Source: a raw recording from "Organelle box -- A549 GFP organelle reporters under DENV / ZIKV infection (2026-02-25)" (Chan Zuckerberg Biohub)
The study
Live A549 human lung adenocarcinoma cells, each well carrying one GFP-tagged organelle marker, were imaged in 3D every 6 h on a spinning-disk confocal in two uninfected wells, a Dengue-infected well and a Zika-infected well. The collection lets organelle markers be compared across these conditions; nobody chose this field for what it shows.

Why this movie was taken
It is one of 18 uninfected control fields with this marker (wells A2 and B2); this one is from well A2. Left: GFP-tagged MAP1LC3B, a marker for autophagosomes, as the archive's maximum projection, which may not span the cells' whole depth; gamma 0.7, and the brightest parts can saturate. Right: label-free phase of the same field, one plane. Scale 0.352 µm per pixel, each panel about 210 µm wide. Only 4 frames, at 0, 6, 12 and 18 h after the first, so cells can move, divide or detach unseen between frames. No virus was added here. Contrast is fixed across the set; bleaching, drift and focus are not corrected. Fields of one well may overlap and are not independent replicates.

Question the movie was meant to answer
In uninfected cells, how is the MAP1LC3B signal distributed, and do it, cell shape or cell number change over 18 h?

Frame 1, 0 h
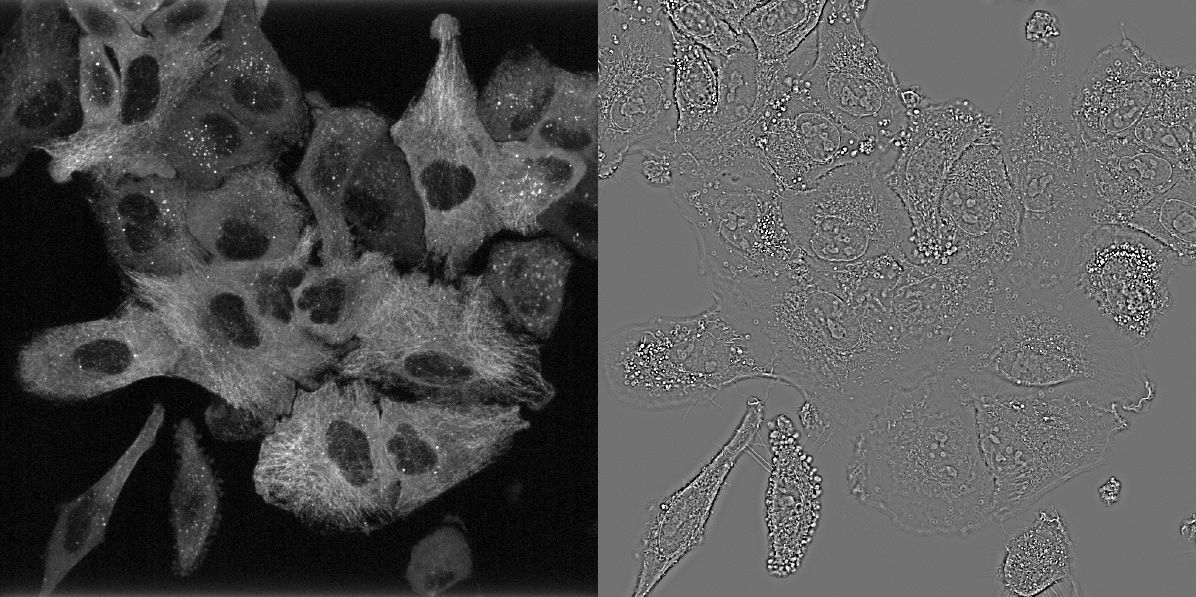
These A549 cells are running basal autophagy. MAP1LC3B is held mostly as a soluble cytosolic pool; in known biology, ATG4 trims it to LC3-I, and the ATG7, ATG3 and ATG16L1 machinery then couples it to phosphatidylethanolamine on growing phagophores. The resulting LC3-II marks autophagosomes as puncta until they fuse with lysosomes. As no virus was added, this field sets the baseline against which Dengue- or Zika-driven changes would be judged.

Most of the tagged LC3B is now diffuse in the cytoplasm and sparse in the nuclei, with a few to a few dozen puncta per cell, so only a small share appears to sit on autophagosome-like structures. Puncta alone cannot separate fast formation from slow clearance, and some could be tag aggregates. In the flattest, best-spread cells LC3B also lies along fine fibres fanning to the cell edge, probably microtubules, which this protein was first found to bind; no tubulin marker confirms it.

The cells differ in marker level and shape. About two dozen form a loose epithelial island with free edges, while below it lie two spindle-shaped cells, one edged with blebs or vesicles. Some cells are packed with refractile granules in phase, possibly lipid droplets or lamellar bodies, and a central cell has a lobed nucleus.

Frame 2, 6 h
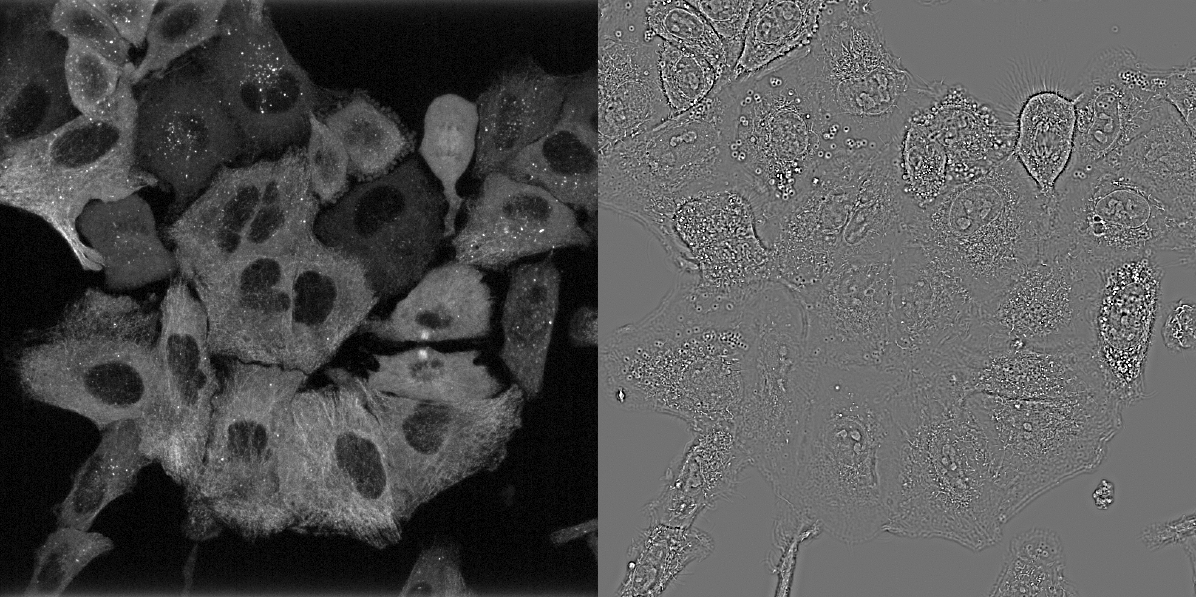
These uninfected cells are still proliferating while keeping basal autophagy. Near the right of the island, two neighbours with small nuclei face each other across a narrow cleft, each with a bright LC3B spot at its edge; the spots lie about 6 µm apart with a gap between them. This is probably late cytokinesis: the intercellular bridge carries microtubule bundles on both sides of the midbody, so paired LC3B spots strengthen the earlier reading of the fibres. The well-spread, fibre-rich cell that occupied this area at 0 h is the likely mother, though the division itself fell between frames.

Above them, another cell is in anaphase. It has rounded up on retraction fibres, and phase shows two chromosome sets about 10 µm apart. Each set leaves a faint dark band in LC3B, which is brightest between them, where the central spindle lies. The cell shows almost no puncta, as known for mitosis, when autophagosome numbers fall (PMC7138195), although whether flux also stops is disputed (PMC5129964).

Elsewhere, cells have spread and rearranged, and cells now contact the island's lower-left edge. Several central cells have lobed or multiple nuclei, perhaps from earlier faulty divisions. Puncta remain sparse and uneven between cells, giving no clear sign of a field-wide autophagy shift.

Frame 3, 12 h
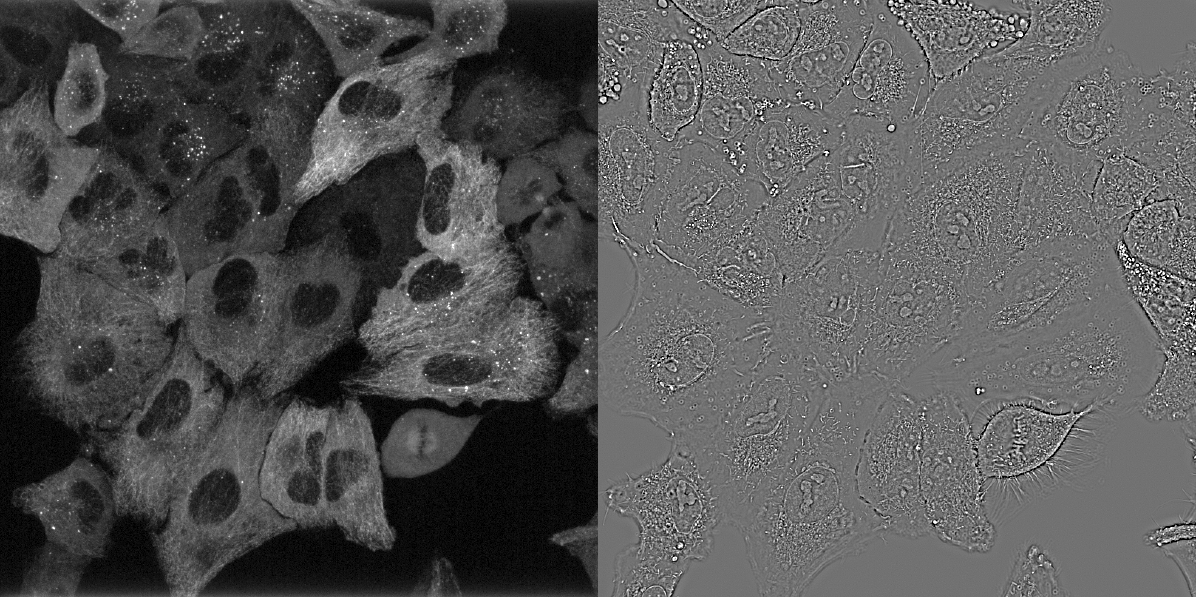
The uninfected cells keep cycling, and LC3B's fibre pattern appears to follow the cycle. A cell at the island's lower right has rounded up on retraction fibres, with its chromosomes lined up in phase as a metaphase plate. LC3B is brighter on both sides of that plate, probably on spindle microtubules, although a soluble pool could also look brighter there if organelles are kept out of the spindle. Like the anaphase cell at 6 h, it shows almost no puncta. Near the right edge, two small cells with small nuclei have paired LC3B spots facing each other, which suggests a second late cytokinesis.

Where the cleft pair and anaphase cell were at 6 h, four bright, well-spread cells now have large nuclei and dense LC3B fibres. They are plausibly the two pairs of daughters, re-spread as interphase microtubule arrays rebuilt, although 6 h gaps leave their lineage unproven.

Cells have also filled the gap at the island's top, by migration, division or both. Puncta cluster near nuclei in some cells and stay scarce in others, so autophagosome load still varies by cell, with no evident field-wide rise.

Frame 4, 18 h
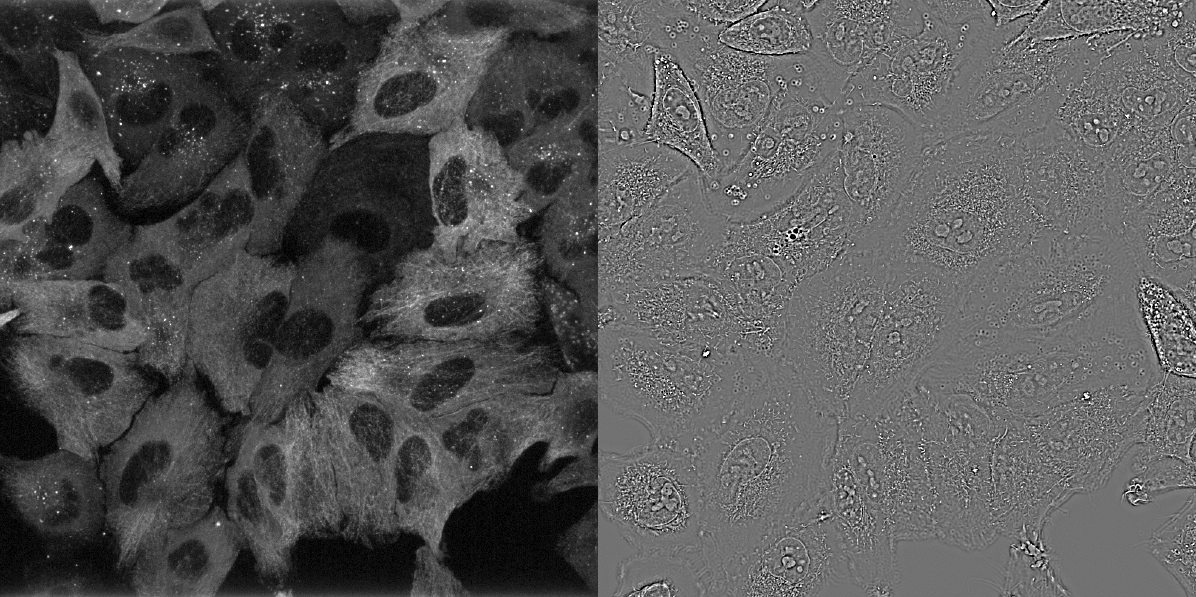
The uninfected cells have moved from rounding and division towards spreading and closing gaps. The metaphase cell has gone from the island's lower right, and flat interphase cells with clear nuclei and dense LC3B fibres now fill that space. It probably finished dividing and its daughters re-spread, though neighbours also moved in and I cannot assign them. The suspected late-cytokinesis pair near the right edge also appears to have flattened, with puncta beside the nuclei. I see no convincing mitotic figure now.

The fibre-rich cells have narrowed the gap below them, and one central cell still overlaps a weakly labelled neighbour, as it did at 12 h. That neighbour's low signal has persisted since 0 h, suggesting stable differences in marker expression.

Over 18 h, cells became more crowded and spread, from about 27 to about 40 visible cells and from roughly 70% to 90% of the field covered, consistent with proliferation plus migration. LC3B stayed mostly diffuse or fibre-like with uneven puncta, whose density per cell area varied between frames without a steady trend. That gives no clear sign of a field-wide autophagy change, but puncta density cannot measure flux.

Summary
These uninfected A549 cells combined basal autophagy with proliferation and migration. In known biology, lipidated LC3B marks autophagosomes until they fuse with lysosomes, while the unlipidated pool stays soluble. Here most LC3B was diffuse in the cytoplasm, with puncta varying from cell to cell and fine fibres, probably microtubules, in flat cells.

At 0 h the cells formed a loose island with open edges. By 6 h one cell was in anaphase, with LC3B brightest between its two chromosome sets, and two neighbours faced each other across a cleft with paired LC3B spots, probably late in cytokinesis. At 12 h another cell held a metaphase plate with LC3B brighter on both sides, while four spread, fibre-rich cells occupied the earlier division area. By 18 h flat interphase cells filled the metaphase cell's place and most gaps had closed. Division probably supplied cells and migration redistributed them, but both acted largely between frames, so lineages remain unproven.

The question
Partly answered. LC3B stayed mainly cytoplasmic and diffuse or fibre-like, low in interphase nuclei, with uneven puncta in all four frames. Round bright puncta numbered about 3.5, 2.5, 3.6 and 3.0 per 1000 µm² of cell area at 0, 6, 12 and 18 h, so there was no steady field-wide shift. Mean signal within cells fell by about a sixth over 18 h; spreading, lower expression, bleaching or focus could each explain it. Two other control fields do not share one trend: puncta density ended lower in one from this well and slightly higher in one from the second well.

Individual cells did change shape, rounding for mitosis at 6 and 12 h and spreading afterwards. Visible cells rose from about 27 to about 40 (approximate, edge cells included) and cover from roughly 70% to 90%, but division and migration across the field's borders cannot be separated, so this is not a growth rate. Puncta number cannot give autophagic flux, and small changes could be hidden by the projection, focus or bleaching. One field cannot represent all the controls.

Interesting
1. LC3B lies along fibres, flanks the metaphase plate (12 h), fills the anaphase midzone (6 h) and marks both sides of the apparent division cleft (6 h). It may bind microtubules, independently of lipidation. I am moderately confident: a soluble pool could look brighter in an organelle-poor spindle, though that would not explain interphase fibres, and any overexpression could exaggerate binding. Test with a tubulin dye, nocodazole, untagged GFP and a lipidation-defective G120A mutant, checking endogenous LC3B too.

2. Puncta are often prominent in dim cells near the island's top, whereas many bright cells are fibre-rich, and the anaphase and metaphase cells have almost none. Autophagy may differ between cells and cycle stages, or bright cytoplasm may hide puncta. Other work agrees that autophagosomes are scarce in mitosis but disputes whether synthesis stops (PMC7138195, PMC5129964). Confidence is low, because some bright cells have both fibres and puncta and only two such mitotic cells were seen. Test by counting puncta against expression and cycle stage in full stacks, with and without bafilomycin, using a tandem reporter, and follow early markers such as ATG13 in mitosis.

3. Several cells have lobed or apparently multiple nuclei from 0 to 18 h. Failed cytokinesis or chromosome missegregation could produce them. I am fairly sure of the shapes but not the cause; overlapping cells could mimic some. Test with nuclear and membrane markers imaged every few minutes, and compare untagged A549 cells.

